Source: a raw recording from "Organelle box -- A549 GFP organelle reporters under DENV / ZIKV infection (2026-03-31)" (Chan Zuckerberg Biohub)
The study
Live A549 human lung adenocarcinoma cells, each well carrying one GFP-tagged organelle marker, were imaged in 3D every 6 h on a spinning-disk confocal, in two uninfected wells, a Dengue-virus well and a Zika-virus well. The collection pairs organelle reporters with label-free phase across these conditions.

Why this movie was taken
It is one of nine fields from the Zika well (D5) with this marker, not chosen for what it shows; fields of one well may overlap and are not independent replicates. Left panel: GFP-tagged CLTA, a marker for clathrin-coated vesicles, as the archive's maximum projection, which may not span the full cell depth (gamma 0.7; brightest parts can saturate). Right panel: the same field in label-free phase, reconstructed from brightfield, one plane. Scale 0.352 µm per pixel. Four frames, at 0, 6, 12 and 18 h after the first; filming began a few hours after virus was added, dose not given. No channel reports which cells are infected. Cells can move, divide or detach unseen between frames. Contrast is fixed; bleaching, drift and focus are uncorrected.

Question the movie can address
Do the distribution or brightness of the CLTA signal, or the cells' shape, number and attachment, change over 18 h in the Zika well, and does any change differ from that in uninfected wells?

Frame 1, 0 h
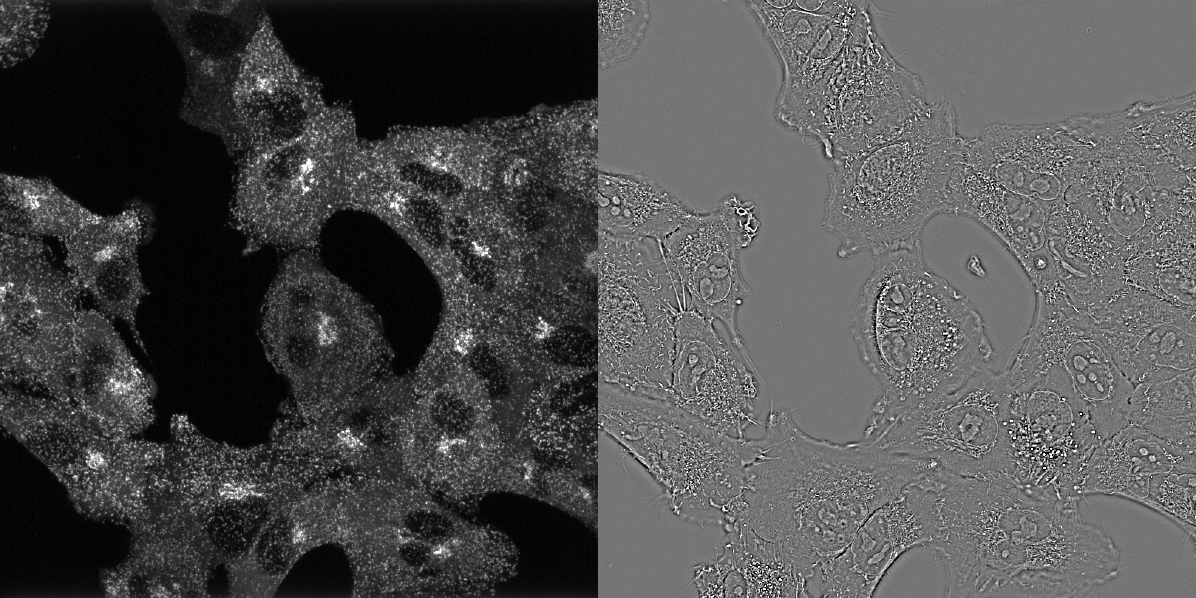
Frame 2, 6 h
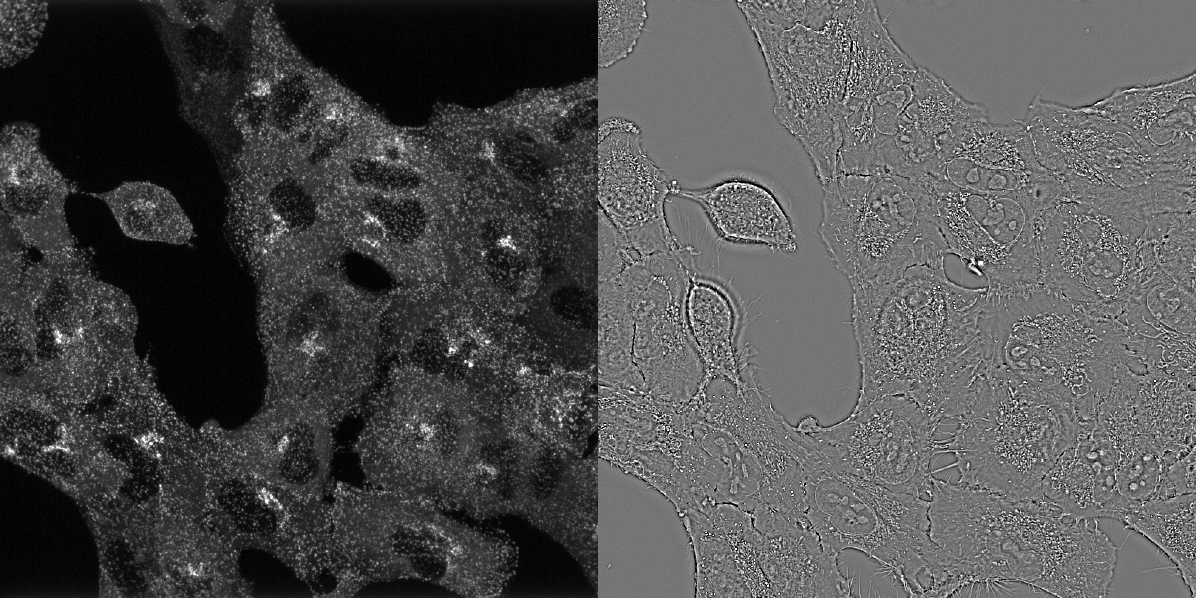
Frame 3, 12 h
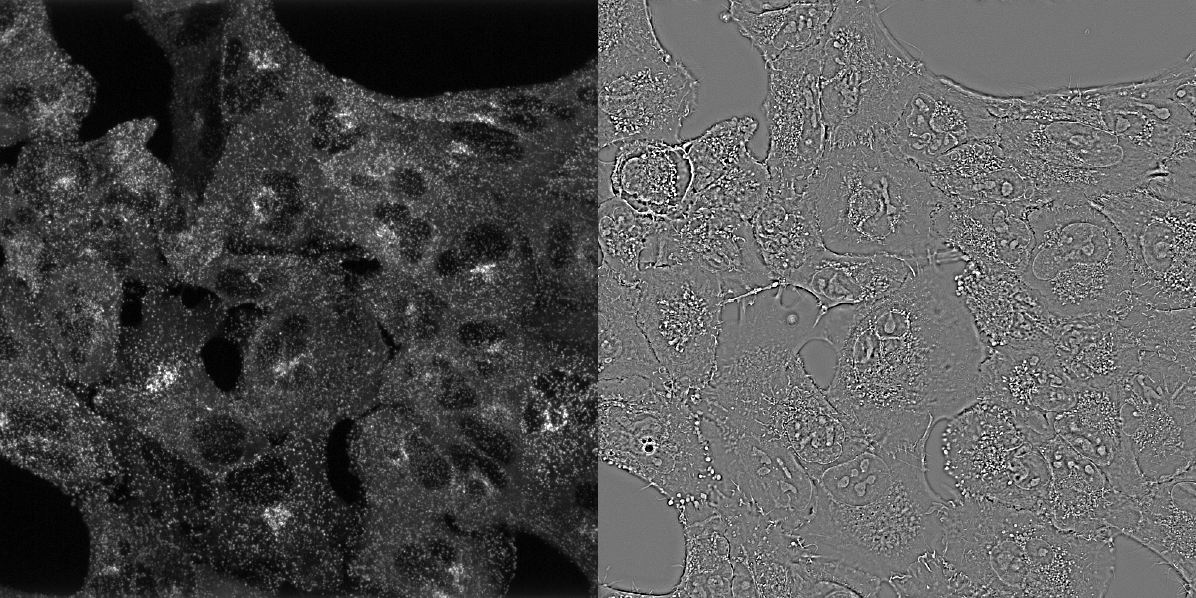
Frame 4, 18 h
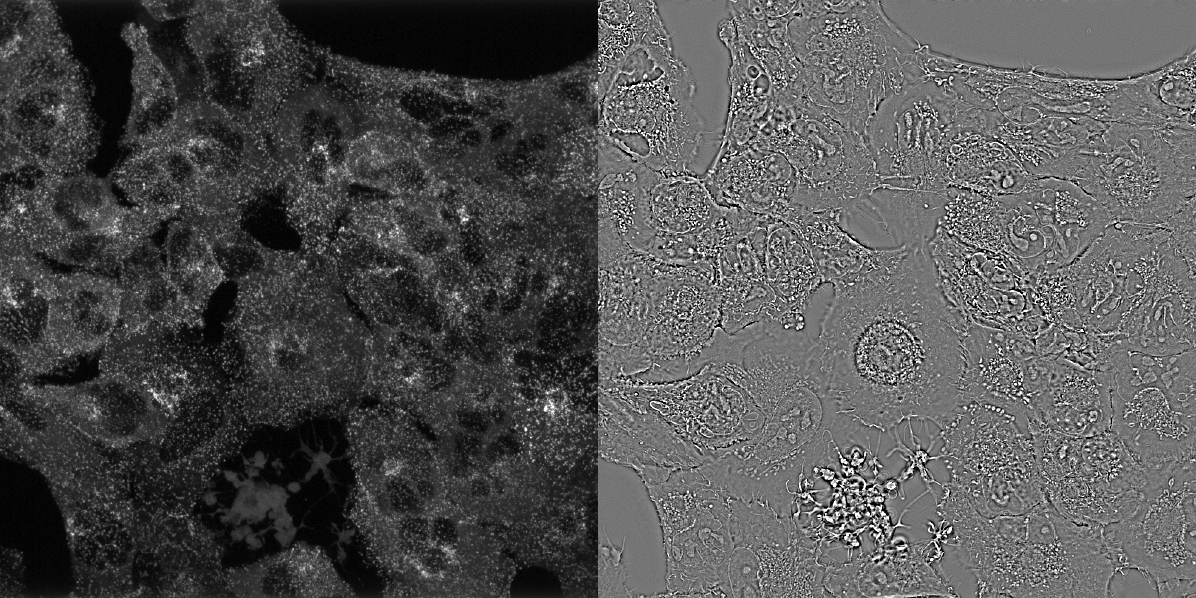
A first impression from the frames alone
Granules gather into a dense-rimmed disc around the nuclear region. Seen: at 12 h granules surround visible nuclei in a thin cell; at 18 h they form a sharp round disc about 25 µm across, with a smooth, nearly granule-free periphery. Known: Zika can gather remodelled ER and cytoskeleton into a perinuclear replication zone. Inference: such a zone, stress-driven organelle collapse or an abnormal mitosis in this multinucleate cell could produce the disc.

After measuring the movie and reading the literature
Cell contents draw into a round central disc
In one large, flat, multinucleate cell in the Zika well, coarse granules drew into a single sharp-edged disc about 25 micrometres wide within six hours while the cell stayed spread; whether it was dividing, stressed or infected could not be tested.

Nothing here tests cause: there is no DNA, spindle, viral or cytoskeletal marker, the phase is one plane, and this is one cell in one frame.

A very large, flat A549 cell with two to three nuclear profiles holds its place through 0, 6 and 12 h, with frame drift of at most 2 px. At 12 h nuclei and nucleoli are plain and coarse granules lie mainly to one side. At 18 h, in what is inferred to be the same cell, no nuclear outline is legible and granules form one closed disc with a dark rim, 23.5-27.2 µm across. Phase texture falls four-fold, from 67.7 to about 17, across its edge. The cell stays spread. The observation is confirmed.

Among 4,897 cell-covered positions in 24 frames of six movies, this disc alone has a step in 16 of 16 sectors. The next has 12 (dengue well), and the best in each uninfected movie has 9. The dengue cell also has granules hiding its nucleus, but no closed rim. The disc is therefore present in 1 of 3 Zika movies, 0 of 1 dengue and 0 of 2 uninfected: too few to link it with Zika.

Clathrin dots do not join the disc; they cover the smooth periphery without a step. Between 12 and 18 h the bright perinuclear patch falls from 49 to 13 µm² while other patches in the field do not change, and the low-GFP area falls at every threshold tried. The patch level at 18 h is nevertheless ordinary for the field, and the cell had an earlier dip at 6 h without a disc.

Early mitosis of a multinucleate cell, with an attached margin, is the best guess (about 40%). Golgi break-up at mitotic entry is known. Against it, no chromosomes are resolved, the margin is flat, two mitotic-looking uninfected cells lack a disc, and the dark core (0.47 of local median) is nearer this cell's earlier nuclei (0.35-0.38) than those cells (0.73-0.76). Stress-related retraction of organelles, hiding intact nuclei, is almost as likely (about 30%).

A Zika compartment is less likely (about 12%): those described are 50-300 µm² in HeLa and one-sided in A549, while this is 436-582 µm² and centred. An overlying cell (10%) or a local focus effect (8%) remains possible. The single phase plane could exaggerate the rim and hide nuclei, and the maximum projection could hide a cell edge.

The record does not report it, and no source paper was found. The decisive next step is the archive's phase stack and virtual nuclear channel for this cell, then DNA and viral staining.

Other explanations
1) Interphase retraction of granular organelles around the nuclei, from stress or early death, nuclei hidden by granules: about 30%. For: core depth near that of nuclei, clathrin flanks, flat margin; a nearby cell has broken down at 18 h; granules hide a nucleus in a dengue-well cell too. Against: the closed circular rim; no blebbing. Untested: death or stress markers.
2) Zika replication compartment or aggresome with a cytoskeletal cage: about 12%. For: Zika well; cages reported in A549. Against: main replication compartments 50-300 µm² in HeLa and one-sided in A549, against 436-582 µm² and centred here; 0 of 2 other Zika movies. Untested: viral antigen.
3) A rounded cell on top of or inside the flat cell: about 10%. For: rim resembles a cell edge. Against: no separate clathrin outline or step, though a maximum projection could hide it.
4) Single-plane focus or height effect alone: about 8%. For: nuclei could simply be out of the phase plane, and an arc-like dark edge already borders the nuclei at 0 h. Against: the clathrin patch and low-GFP area also changed.

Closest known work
Nearest opened: PMC13288479 (passages). Same cell line; Zika and West Nile replication vesicles cluster beside the nucleus, with vimentin and tubulin cages. Differs: one-sided, stained for virus. What is left as new is only the appearance: one closed, centred phase disc with clathrin dots still spread, in one cell.
PMC10754076 (passages): Zika gathers ER in perinuclear compartments of 50-300 µm² in HeLa, from 16 h; ER and viral markers, not phase.
PMC4679863 (passages): Golgi ribbon breaks up from G2 to prometaphase; fits the weaker clathrin patch; no disc in the passages.
PMC13258745 (passages): contractile perinuclear actomyosin in early mitosis; acts on chromosomes; A549 not found in the passages.
PMC5303270 (passages): Zika and dengue cause extra centriolar foci and multipolar spindles in HeLa.
PMC12968617 and PMC7381349: not opened, abstracts only; vimentin cage and organelle reorganisation in Zika infection.

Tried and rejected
First ring detector: top hits were free cell edges; main disc only rank 7. Segmentation detector: main disc rank 4. Sector test restricted to cell-covered ground: main disc first, 16/16; this restriction was chosen after seeing the disc, so its uniqueness is descriptive, not a significance test. Mitosis comparison: did not settle it and the core depth leans against. An interphase control at (240,402), frame 4, missed a nucleus (0.84) and was dropped. Clathrin measurement of a check included empty background at 0 h; repeated on foreground only with field controls. Saturation and field-wide defocus or bleaching rejected as sole cause. Local focus not excluded.

